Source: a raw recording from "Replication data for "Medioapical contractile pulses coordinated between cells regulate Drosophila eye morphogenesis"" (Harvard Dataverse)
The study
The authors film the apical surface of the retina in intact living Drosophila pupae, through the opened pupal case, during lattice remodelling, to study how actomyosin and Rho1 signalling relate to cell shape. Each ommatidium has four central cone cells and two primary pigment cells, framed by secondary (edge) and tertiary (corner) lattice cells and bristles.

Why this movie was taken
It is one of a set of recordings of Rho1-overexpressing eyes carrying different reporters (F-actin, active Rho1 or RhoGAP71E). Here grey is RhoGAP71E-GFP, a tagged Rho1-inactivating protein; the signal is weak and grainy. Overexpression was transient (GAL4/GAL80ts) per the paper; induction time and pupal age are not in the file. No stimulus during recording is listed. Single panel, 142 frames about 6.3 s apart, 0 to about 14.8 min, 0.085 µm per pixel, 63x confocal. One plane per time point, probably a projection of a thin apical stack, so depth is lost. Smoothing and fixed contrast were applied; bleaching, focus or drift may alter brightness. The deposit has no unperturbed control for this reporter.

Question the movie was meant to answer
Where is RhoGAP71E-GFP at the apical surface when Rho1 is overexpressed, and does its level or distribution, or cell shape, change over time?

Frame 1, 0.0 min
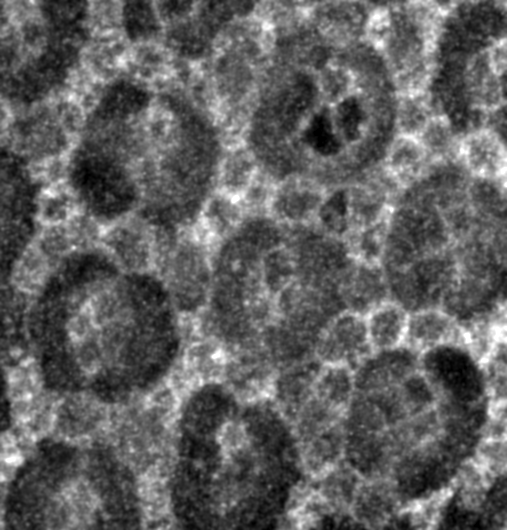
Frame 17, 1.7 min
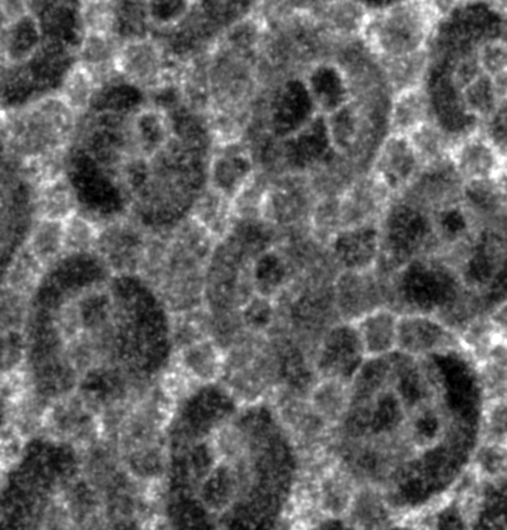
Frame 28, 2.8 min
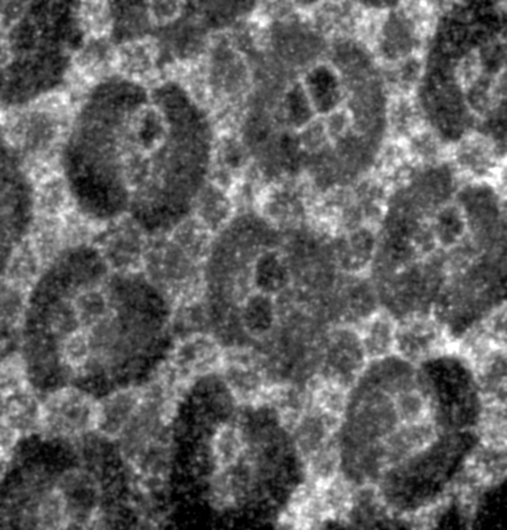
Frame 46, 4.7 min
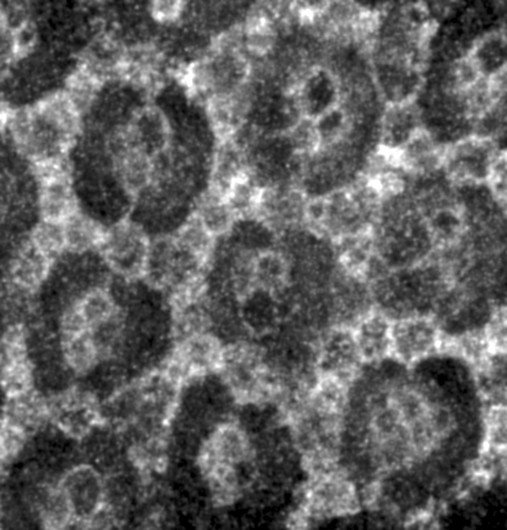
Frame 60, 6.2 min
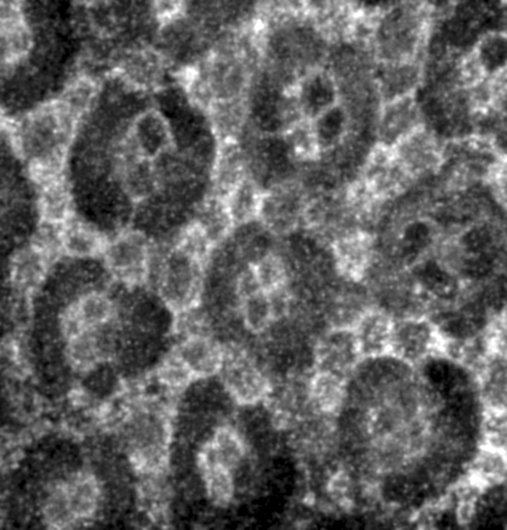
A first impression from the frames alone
The empty state passes between neighbours within a quartet, as if the cells trade apical area. Seen: in the top ommatidium the emptiest cells are first the lower pair and left cell, then the upper and left cells (about 2 min), the upper and lower-right cells (5-8 min), the left cell (9.2-12.2 min) and finally the lower one (13.4-14.8 min). In the right-hand ommatidium the left pair is empty at 6.7-8.7 min, and the upper cell at 11.3-13.4 min. The primary-cell frame changes less than the cells inside it. Inference: the cells may be coupled in a tug-of-war, one contracting and stretching another inside a nearly fixed frame, which would set the order of emptying. Independent fluctuation in each cell could also produce this.

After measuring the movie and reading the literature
Lens cells in one fly ommatidium empty in turn
In a fly eye with extra Rho1, the four central cells of an ommatidium take turns being large and dim in a Rho1-inactivating protein, but a near-constant shared area, as if they traded space, appears in only 1 of 4 quartets measured, and there only after the first minutes.

First, what is missing or went against the idea. Cutting a cone-cell border, the test of coupling, cannot be done on a recording; there is no myosin channel, depth stack or unperturbed control. The test that can be done, whether the quartet total varies less than independent cells allow, came out against area trading in 3 of 4 quartets.

What is seen is real. In both ommatidia named by the reader (2 of 2), cone cells take turns being wide and nearly free of RhoGAP71E-GFP. In the top one the emptiest cell is the lower, left, upper (with the lower right close behind), left again, then lower again (pictures). Wide cells are empty in all 12 cells of the three well-outlined quartets. Rim blur could exaggerate this in tiny cells; among larger areas it holds in 4 of 4 top cells but is weak or absent in some central and second-movie cells.

One early step is instrumental in part. At frames 19-20 the entire field jumps, as after refocusing; the top quartet loses a third of its area in that frame. The projection hides depth, so focus contributes there. Later turns are gradual and opposite in neighbouring cells, which focus alone would not give.

The top quartet after frame 37 is the exception: its total is 24.6 +- 1.9 um2 while one cell varies almost eight-fold. The variance ratio is 0.09, p about 0.005 after correction for 16 tests, and it is stable in 6 of 6 segmentations. But over the whole movie the same quartet gives 1.62, having halved in size; the window was chosen after looking; one touching pair rises and falls together; and mixing cells of two ommatidia can match it (second of 70). The central quartet has opposed touching pairs but an unremarkable total. The second-movie quartet gives 1.43-1.75. The right quartet is poorly outlined.

The best-supported reading is largely independent cycles in cells sharing a confined space, with compensation in one quartet. Contraction and coupling are inferences, and nothing is claimed beyond the four quartets.

The source paper could not be opened; its title concerns pulses coordinated between cells. The nearest opened paper, PMC8180261, already reports pulsing medial myosin in cone cells, and PMC4656187 reports neighbour effects in the amnioserosa. What remains as possibly new is the minute-scale turn-taking of this reporter under Rho1 overexpression and one quartet with a constant total.

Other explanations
1. Area trading in a nearly fixed frame (about 20%). For: 1 of 4 quartets, T after frame 37 (ratio 0.09; L-U -0.79, L-R -0.71). Against: 3 of 4 quartets do not show it; over the whole movie T itself has ratio 1.62, having shrunk from about 50 to about 25 um2; touching U-R is +0.66; no consistent lead-lag; mixed sets of four T/C cells reach 0.07, T ranking second of 70. The window from 38 was chosen after seeing the trace (from frame 21, p 0.004-0.02).

2. Focus, tilt or depth of a tapered cell, hidden by the projection (about 10% as main cause; a definite contributor at frames 19-20). For: the field-wide jump. Against: later turns are gradual and opposite in sense within one quartet.

3. Segmentation geometry (about 5% as sole cause): a moving shared border transfers area automatically, so negative pairs are partly built in. It does not by itself fix the total.

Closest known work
Nearest opened: PMC8180261 (passages read). Same: cone cells of the pupal retina, pulsatile apical-medial myosin meshworks, correlated junction lengths, primary cells pulling on cone cells. Differs: no Rho1 overexpression, intercalation over about 10 h, no minute-scale quartet area sums or RhoGAP71E in the passages read.

PMC4656187 (passages read): amnioserosa; anti-phase neighbours facilitate and in-phase neighbours compete in shape change. Same idea, other tissue.
PMC5443664 (passages read): cone-cell apical area depends on myosin II; no pulses in the passages read.
PMC12848579 (passages read): states that lattice and primary cells pulse. PMC11398702 (passages read): nothing relevant.
PMC10737437 (source) and PMC8908789: not openable.

Left as new: minute-scale turn-taking of RhoGAP71E emptying in cone cells under Rho1 overexpression (not found in the passages and abstracts read; source unchecked), and constant total area in 1 of 4 quartets.

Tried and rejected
Core intensity as the compensation measure: 0 of 4 quartets significant in any window. Touching versus diagonal pairs: no difference. Lead-lag: no consistent order. Right-quartet areas: cell R's edge is lost, so R counts only weakly. Lower-right, left-top and bottom-middle ommatidia and two more in movie 2: looked at, not segmented. Bottom-middle and movie-2 quartets visibly change overall size or outline, which does not favour a fixed total. First analysis scripts failed for a missing file and were rerun. Cannot be run here: border ablation, myosin imaging, z-stacks, unperturbed control. Searches gave no match.

